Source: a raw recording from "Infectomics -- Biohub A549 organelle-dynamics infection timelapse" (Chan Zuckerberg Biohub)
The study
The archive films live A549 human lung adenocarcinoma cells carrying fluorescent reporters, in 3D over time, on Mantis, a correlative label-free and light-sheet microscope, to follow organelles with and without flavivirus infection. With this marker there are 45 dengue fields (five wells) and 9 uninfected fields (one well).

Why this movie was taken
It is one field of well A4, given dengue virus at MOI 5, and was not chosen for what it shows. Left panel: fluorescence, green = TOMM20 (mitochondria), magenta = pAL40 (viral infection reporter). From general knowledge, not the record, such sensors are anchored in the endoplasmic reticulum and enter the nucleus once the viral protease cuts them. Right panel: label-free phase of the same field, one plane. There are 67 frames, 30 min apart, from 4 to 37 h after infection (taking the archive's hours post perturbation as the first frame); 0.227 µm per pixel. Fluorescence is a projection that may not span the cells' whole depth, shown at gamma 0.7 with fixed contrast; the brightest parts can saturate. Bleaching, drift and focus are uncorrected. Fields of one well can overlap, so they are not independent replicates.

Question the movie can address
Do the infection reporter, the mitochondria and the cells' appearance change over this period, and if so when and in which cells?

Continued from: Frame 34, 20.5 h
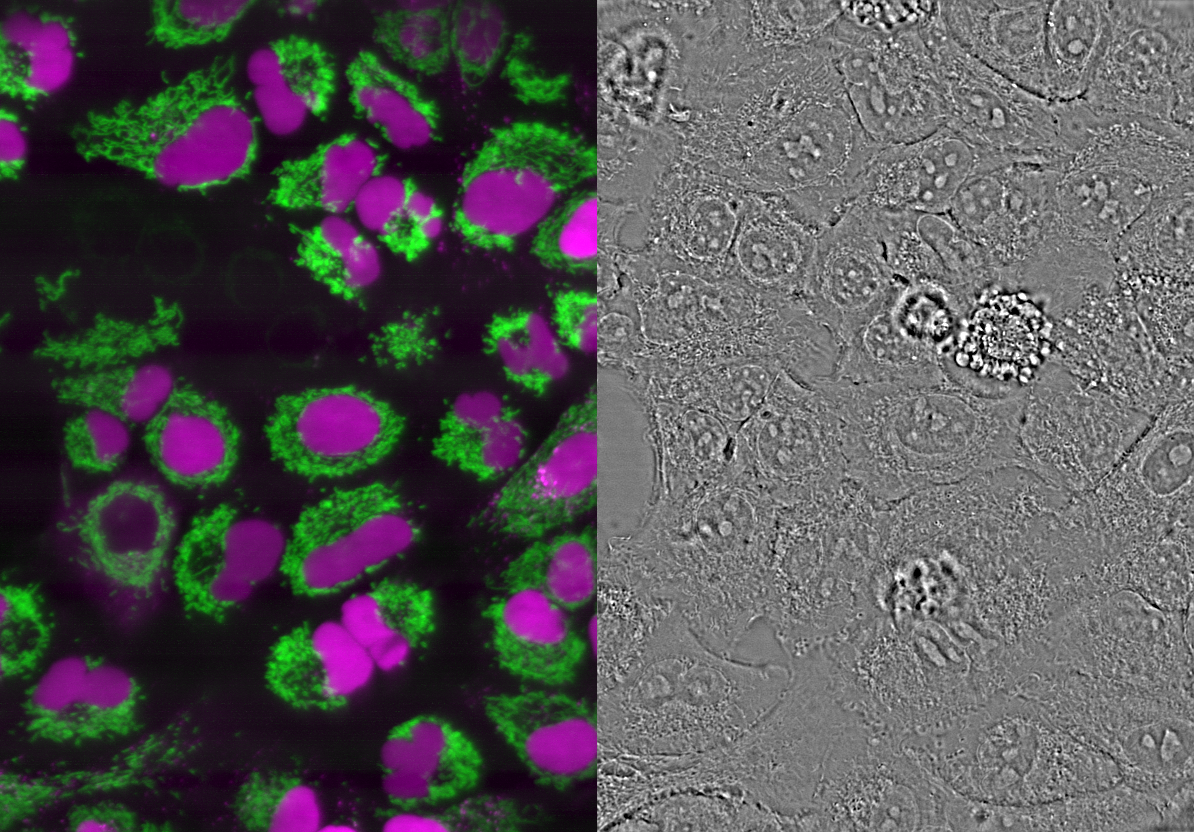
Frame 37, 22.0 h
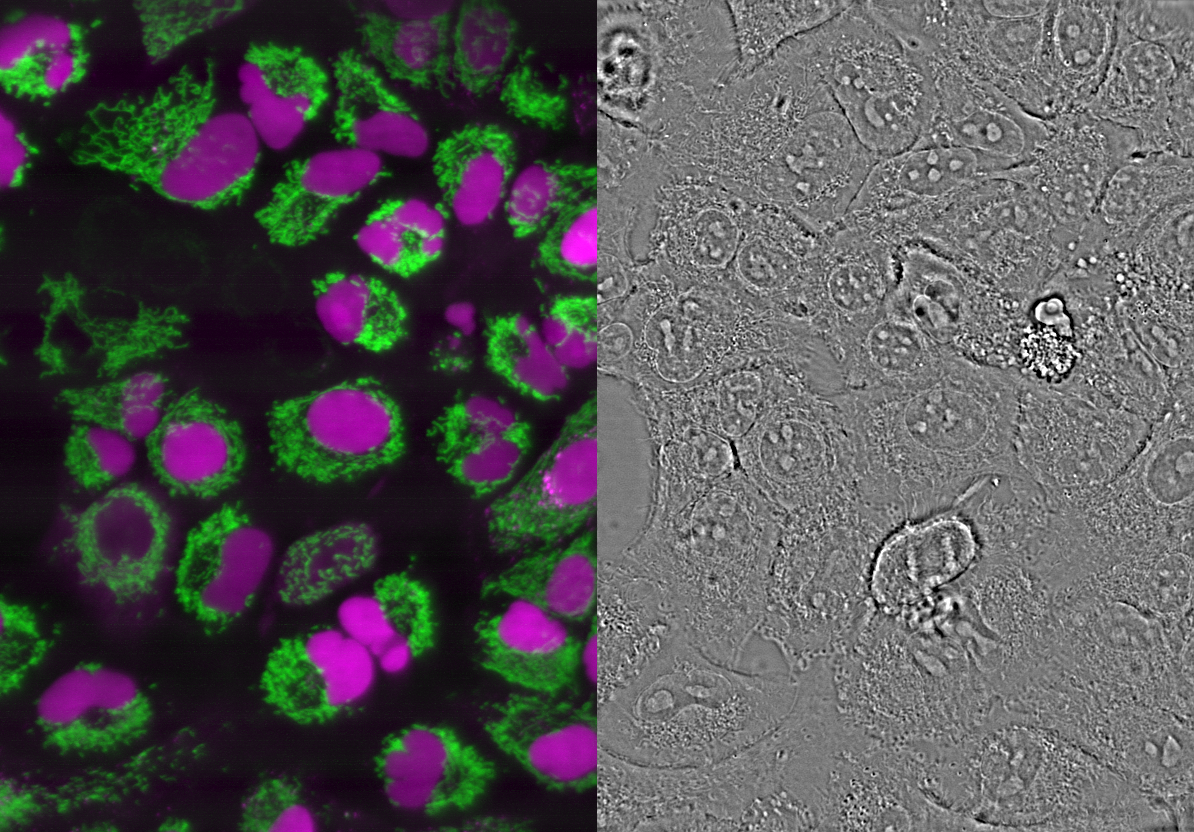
Two more cells with pAL40-filled nuclei go through mitosis. The large upper-right cell's nuclear signal has spread through its body by 21.0 h, as expected after envelope breakdown. By 21.5 h it is rounded, with scattered short mitochondria, and by 22.0 h it is two daughters, one nucleus refilled and the other still dim beneath mitochondria. Such fast refilling again fits re-import of a soluble pool and cannot show new cleavage. The cell against the lower remnant is caught in anaphase at 22.0 h: phase shows two parallel bands across a rounded-up cell, probably the separating chromosome sets, its mitochondria in short pieces are kept out of the middle, and its nuclear signal has dispersed.

The collapse beside the upper remnant is now convincingly a death: TOMM20 nearly vanishes by 21.0 h and the debris condenses. A rounded pAL40-positive body appears beside it at 21.5 h and persists. It is probably a bleb retaining soluble reporter, so the dead cell's pAL40 was not all lost; some may have been outside the projection.

The once-ruptured daughter's nuclear lobes now surround a mitochondrial hub, extending the earlier indentation. The dim left-central nucleus remains dim, and no new activation is evident.

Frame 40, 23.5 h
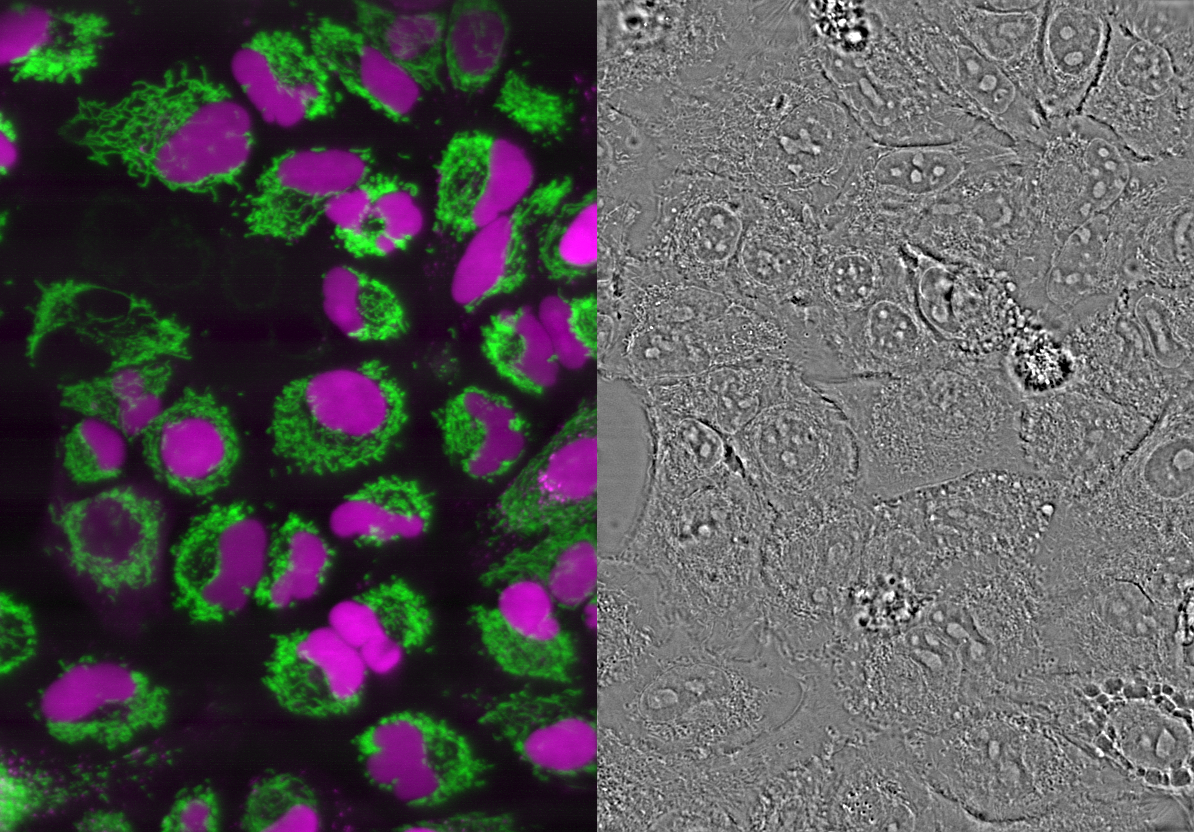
The two recent divisions finish, and reporter re-enters all four nuclei. The anaphase cell against the lower remnant is two daughters with refilled nuclei by 22.5 h, which then separate and regain mitochondrial networks. The two neighbouring upper-right nuclei belong to the sisters born by 22.0 h: the one that was dim beneath mitochondria is smooth and bright by 22.5 h, as import completes and the mitochondria move aside. Re-import of soluble reporter explains both pairs.

At the upper edge, a cell with little visible pAL40 rounds by 22.5 h and is a refractile, blebbed mass by 23.0 h as its TOMM20 disappears, probably apoptosis. Beside the earlier dead cell, the pAL40-positive body becomes two at 22.5 h and vanishes by 23.0 h, probably through bleb rupture and leakage.

A lower-right cell with a filled nucleus forms a row of bubble-like structures from 22.5 h, a ring around the nucleus by 23.5 h, while its nucleus and mitochondria remain intact. The bubbles lie inside the cytoplasm, so this is vacuolation rather than blebbing. Nothing like it is seen in the uninfected fields, but its link to dengue is unproven. The dim left-central nucleus stays dim.

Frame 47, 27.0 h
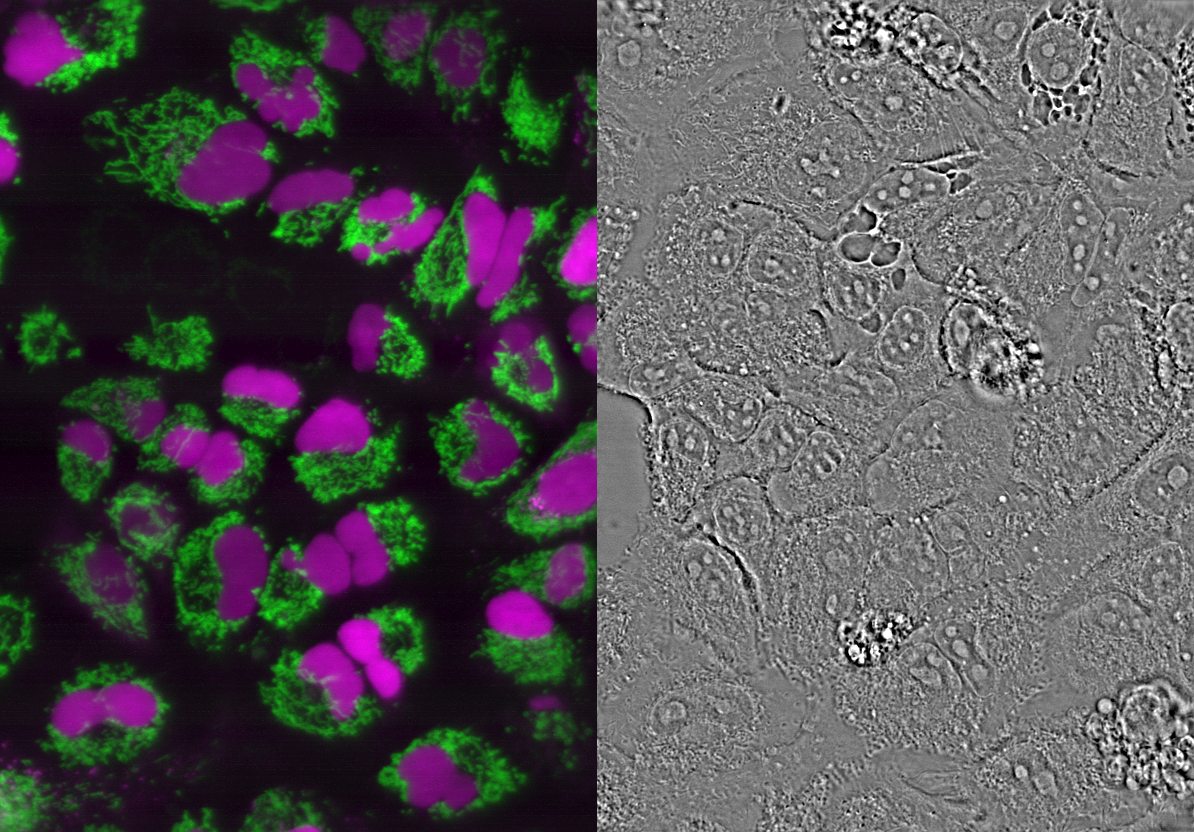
Four left-central, central and left cells divide while keeping their individual reporter levels. The large central cell and the persistently dim cell round by 24.0 h, then split by 24.5 h. The ringed cell, whose nucleus filled after 15 h, is a sphere at 24.5 h and a pair at 25.0 h. Farther up the left side, a cell with TOMM20 but almost no pAL40 contracts at 25.5 h and is two by 26.0 h. Daughters of the two filled cells refill quickly, whereas the dim cell's daughters stay dim. The amount of soluble reporter is thus inherited, whatever produced it.

The once-ruptured lobed cell spills its pAL40 again at 25.0 h as mitochondria clump, and its nucleus is refilled by 25.5 h. A lobed right-hand cell does the same at 26.5 h, with partial recovery by 27.0 h. Recurrence supports fragile, resealing nuclear envelopes, perhaps strained by indentation; focus remains an alternative.

Vacuolation spreads. Bubbles pack the cytoplasm beside the brightest nucleus, at the right edge, from 24.5 h, ring a weakly filled upper-right cell from 25.5 h and swell in an almost unlabelled central cell from 26.0 h. The lower-right ringed cell collapses by 27.0 h into a blebbed mass, losing its filled nucleus and most TOMM20, so its bubbles preceded death; the others are still intact.

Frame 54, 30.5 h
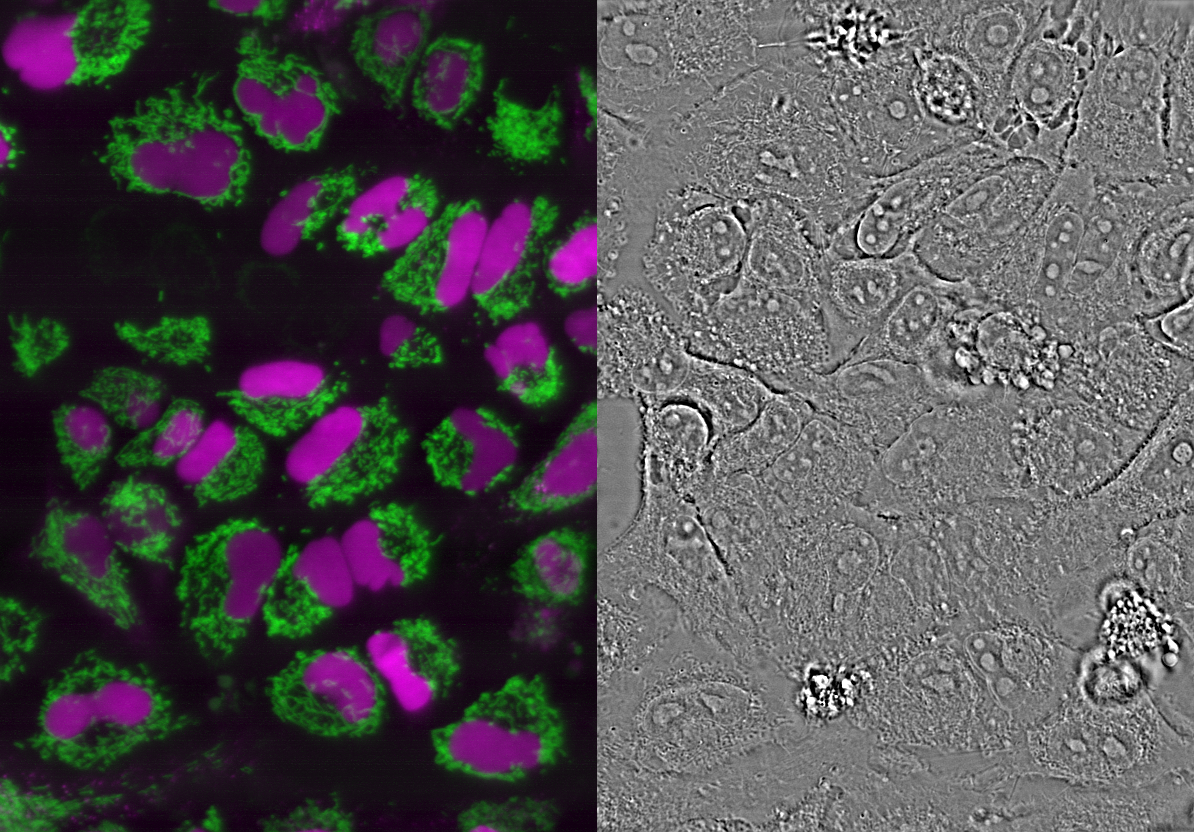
Two more cells with pAL40-filled nuclei die, probably by apoptosis, while no new division is evident. The cell beside the upper-edge debris loses its filled nucleus by 27.5 h and becomes a blebbed mass that then compacts. At lower right, a brightly filled cell keeps its nucleus through 28.5 h above hazy, poorly resolved mitochondria. By 29.0 h that nucleus has broken into rounded pAL40 bodies, and by 30.5 h only faint haze and refractile debris remain. The haze could be early mitochondrial injury, or partial rounding out of focus. Deaths now more often follow nuclear reporter, but most labelled cells carry it, so the link to released reporter is not specific. Uninfected fields imaged alike show only occasional remnants, which favours infection over light stress as the background cause.

The bubble-ringed upper-right cell survives with its ring reduced, and a weakly filled left-edge cell also becomes bubbly by 28.5 h without dying, so such vacuoles do not reliably precede death. The right-hand cell that spilled pAL40 refills its lobed nucleus by 28.0 h, again favouring envelope resealing. The dim left-central cells stay dim, and survivors keep extensive mitochondrial networks.

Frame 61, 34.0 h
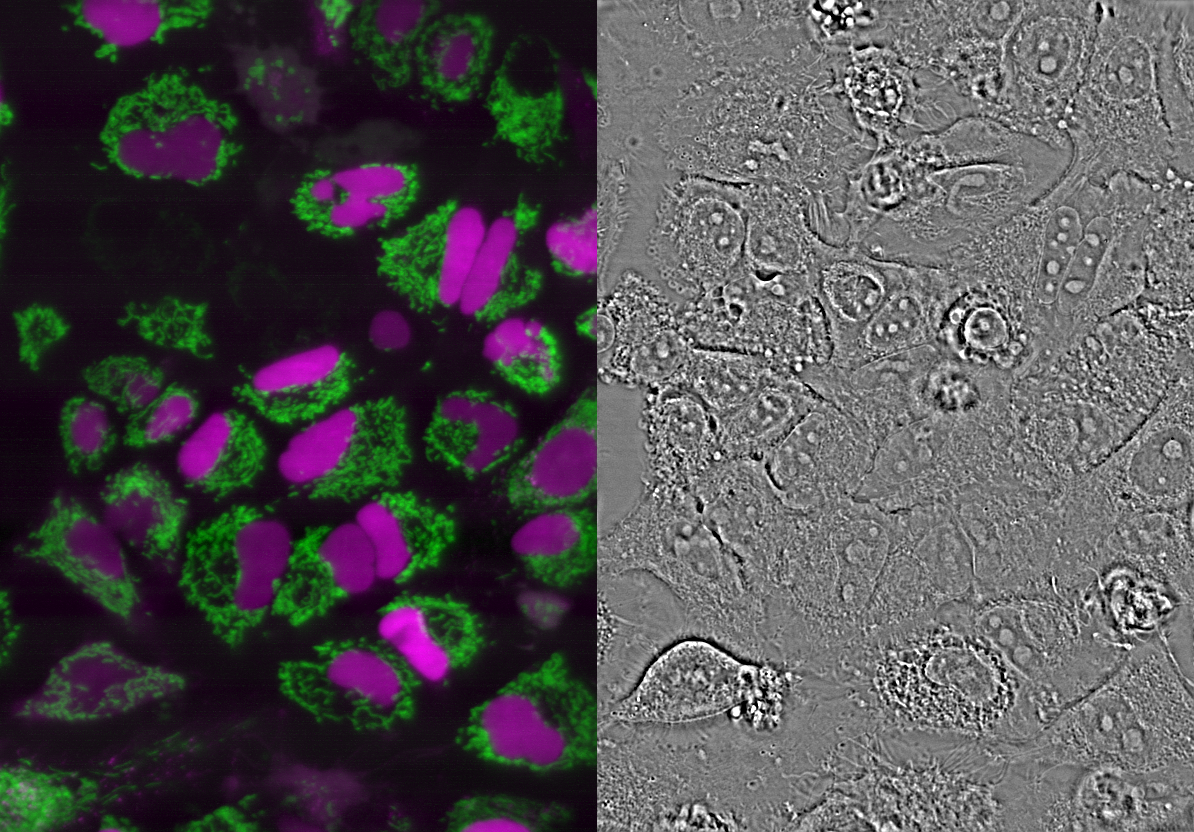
At least four more cells with pAL40-filled nuclei die, probably by apoptosis, and no division is evident. In the upper-centre cell, the lobed nucleus and mitochondria are intact at 32.0 h, draw together by 33.0 h, and by 33.5 h the cell is a refractile mass losing both markers. The cell lower down, left of the bright lobed one, loses its filled nucleus by 33.0 h. The third, already blebbed at 30.5 h, loses its TOMM20 while a rounded pAL40 body persists, probably retained in a shrunken nucleus or bleb. The fourth, at the lower edge, has a filled nucleus at 33.0 h that is only a diffuse haze over refractile debris by 33.5 h.

At lower left, a filled nucleus abruptly spills pAL40 by 34.0 h as the cell draws up. Mitotic entry, envelope rupture or early death could explain this.

Deaths now outpace divisions. The uninfected fields, crowded and lit the same way and expressing the same reporter, show only occasional remnants, so late infection is the likelier cause, though which deaths are virus-driven cannot be told here. Survivors keep threadlike mitochondria and largely steady nuclear pAL40, including the lower-centre cell that gains a dense perinuclear ring of vesicles or droplets by 33.0 h. Smaller bubbles also gather in the left cells with little pAL40 from about 32 h.

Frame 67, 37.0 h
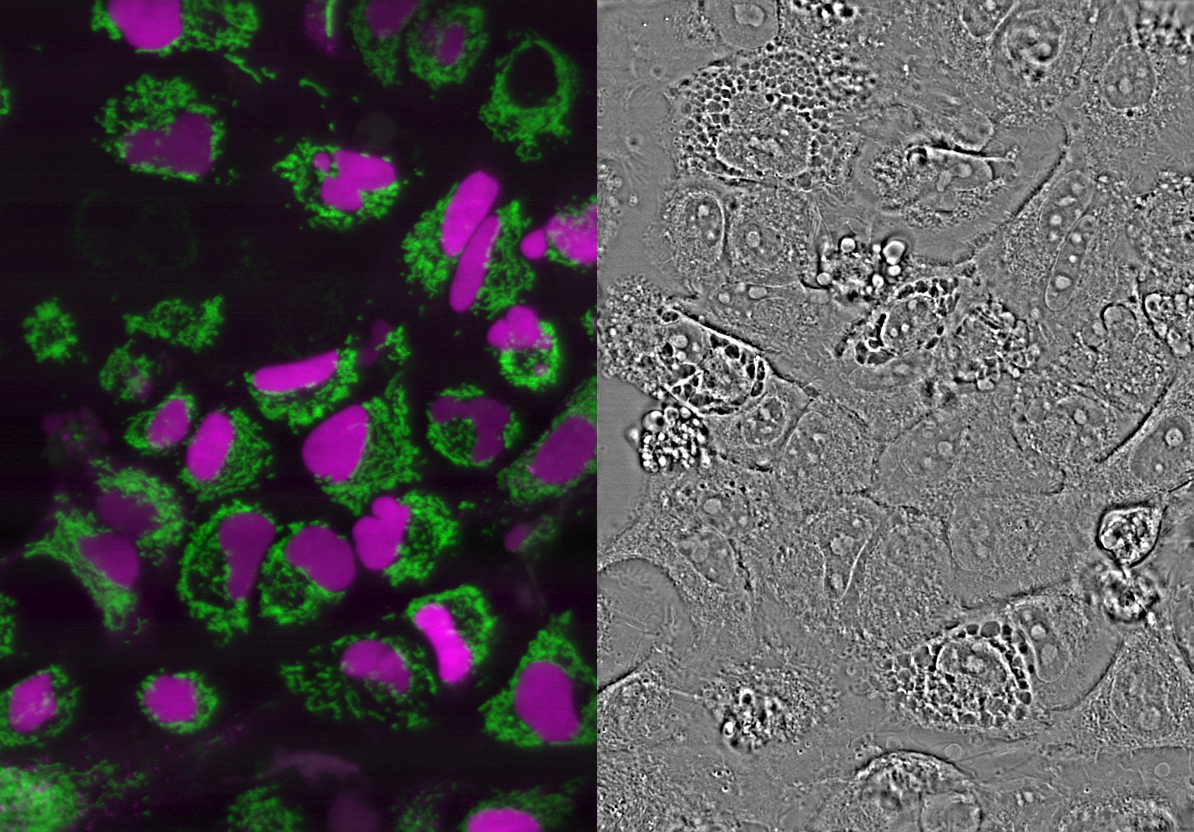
Conspicuous vacuoles develop in at least four cells, the clearest late change. The lower-centre cell's vesicle ring swells into large compartments, the upper-left cell and a weakly labelled central cell develop similar bubbles around 35.5 to 36.0 h, and bubbles already present in the weakly labelled left cells enlarge. Nuclei remain visible, and the two well-labelled cells keep their mitochondria with no nuclear pAL40 gain. Dilated ER or endolysosomes could be responsible; Zika virus provokes extensive ER-derived vacuoles before a paraptosis-like death (PMC6971992). The uninfected fields stay free of such cells at 37 h, and weak labelling in some vacuolated cells argues against reporter load.

The lower-left cell divides, and both daughters have refilled nuclei by 35.5 h, settling its spill at 34.0 h as mitotic entry. In the long-dim left-central lineage, one daughter's nucleus brightens by more than half after 35.5 h, while its sister stays dim. Three others die by 36.5 h, probably by apoptosis: a filled right-edge cell, a weakly filled left cell and a nearly unlabelled central one.

Over the movie, nuclear pAL40 rises from about 8 h onward, cell by cell, and vacuolation and death increase late. Uninfected fields show none of the nuclear filling or vacuoles, so dengue is the best explanation, though no viral protein is shown here.

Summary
A549 cells go on crawling, dividing and reorganising their mitochondria while pAL40 shifts from cytoplasm to nucleus. At 4 h the reporter is a cytoplasmic and nuclear-rim haze with puncta around dark or faint nuclei. The first nuclei rise between 7 and 8 h, several by 9.5 h, and by 15.5 h most well-labelled cells have filled nuclei and little cytoplasmic haze. Each cell starts at its own time: nuclei reach half their final brightness from about 8.5 h (bridge cell) to 17 h (ringed left-central cell).

Mitosis recurs from 5.5 h to about 35 h. Rounding cells break their mitochondria into short pieces, then rebuild networks. Once filled, a nucleus disperses its pAL40 in mitosis and its daughters usually refill within about 30 min. The refilling fits re-import of soluble reporter, and filled nuclei do not prevent division.

Two sisters with dim nuclei die by 10 and 13.5 h. Further deaths, probably apoptotic, follow, mostly from 20.5 h, and outpace visible divisions after about 27 h. Vacuolated cells appear from 22.5 h and are most conspicuous from 35.5 to 37 h. Survivors keep mitochondrial networks.

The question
Yes for the reporter and for cell appearance; little for the mitochondria. Nuclear pAL40 rises in most labelled cells between about 7 and 15.5 h (compare 4.0, 9.5 and 15.5 h). One left-central cell follows from about 15 h, and its neighbour's lineage stays dim until one daughter brightens after 35.5 h. In three fields of the one uninfected well, nuclei never fill and haze persists, while two further dengue wells fill as this one does, so baseline signal, reporter accumulation or focus cannot explain the shift. A similar ER-anchored sensor also enters nuclei from about 8 h in dengue-infected but not mock-infected cells (PMC9640912). Infection with protease release is therefore the best reading, although viral-protein staining is still needed to confirm it cell by cell. Mitochondria change mainly with migration, mitosis and death. TOMM20 dims by nearly half, but equally without virus, so that is probably bleaching. Deaths and vacuoles increase late (22.5 to 37.0 h). The uninfected fields show only occasional remnants and no vacuolated cells, so both are probably infection effects, directly or through stress.

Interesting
1. Two interphase cells with lobed nuclei spill pAL40 and regain it within about 0.5 to 1.5 h: one at 18.0 and again at 25.0 h, another at 26.5 h. This could be nuclear-envelope rupture and repair where a mitochondria-rich centrosomal region presses in. Dengue protease also degrades nucleoporins (PMC7354628), which might weaken the barrier. Confidence is moderate, because focus may contribute, and uninfected nuclei hold too little reporter to show a leak. Test with a constitutive NLS reporter, cGAS or CHMP4B, a centrosome marker and lamin staining, in infected and uninfected cells.

2. Vacuoles pack the cytoplasm around intact nuclei, in cells from almost unlabelled to the one with the brightest reporter nucleus (24.5 h), so reporter level does not predict them. One such cell died by 27.0 h; another lost most of its vacuoles and lived. Vacuolation is clear and absent from the uninfected fields; its source is unknown. In Zika infection such vacuoles derive from the ER (PMC6971992). Test with ER, LAMP1 and macropinosome markers, dengue NS3 staining and protease or PIKfyve inhibition.

3. Sisters born at 6.0 h die about 3.5 h apart with dim nuclei, suggesting an inherited defect. Confidence is low, from one pair. Test by comparing sister death times across many lineages, with chromosome and p53 reporters and a lower light dose.

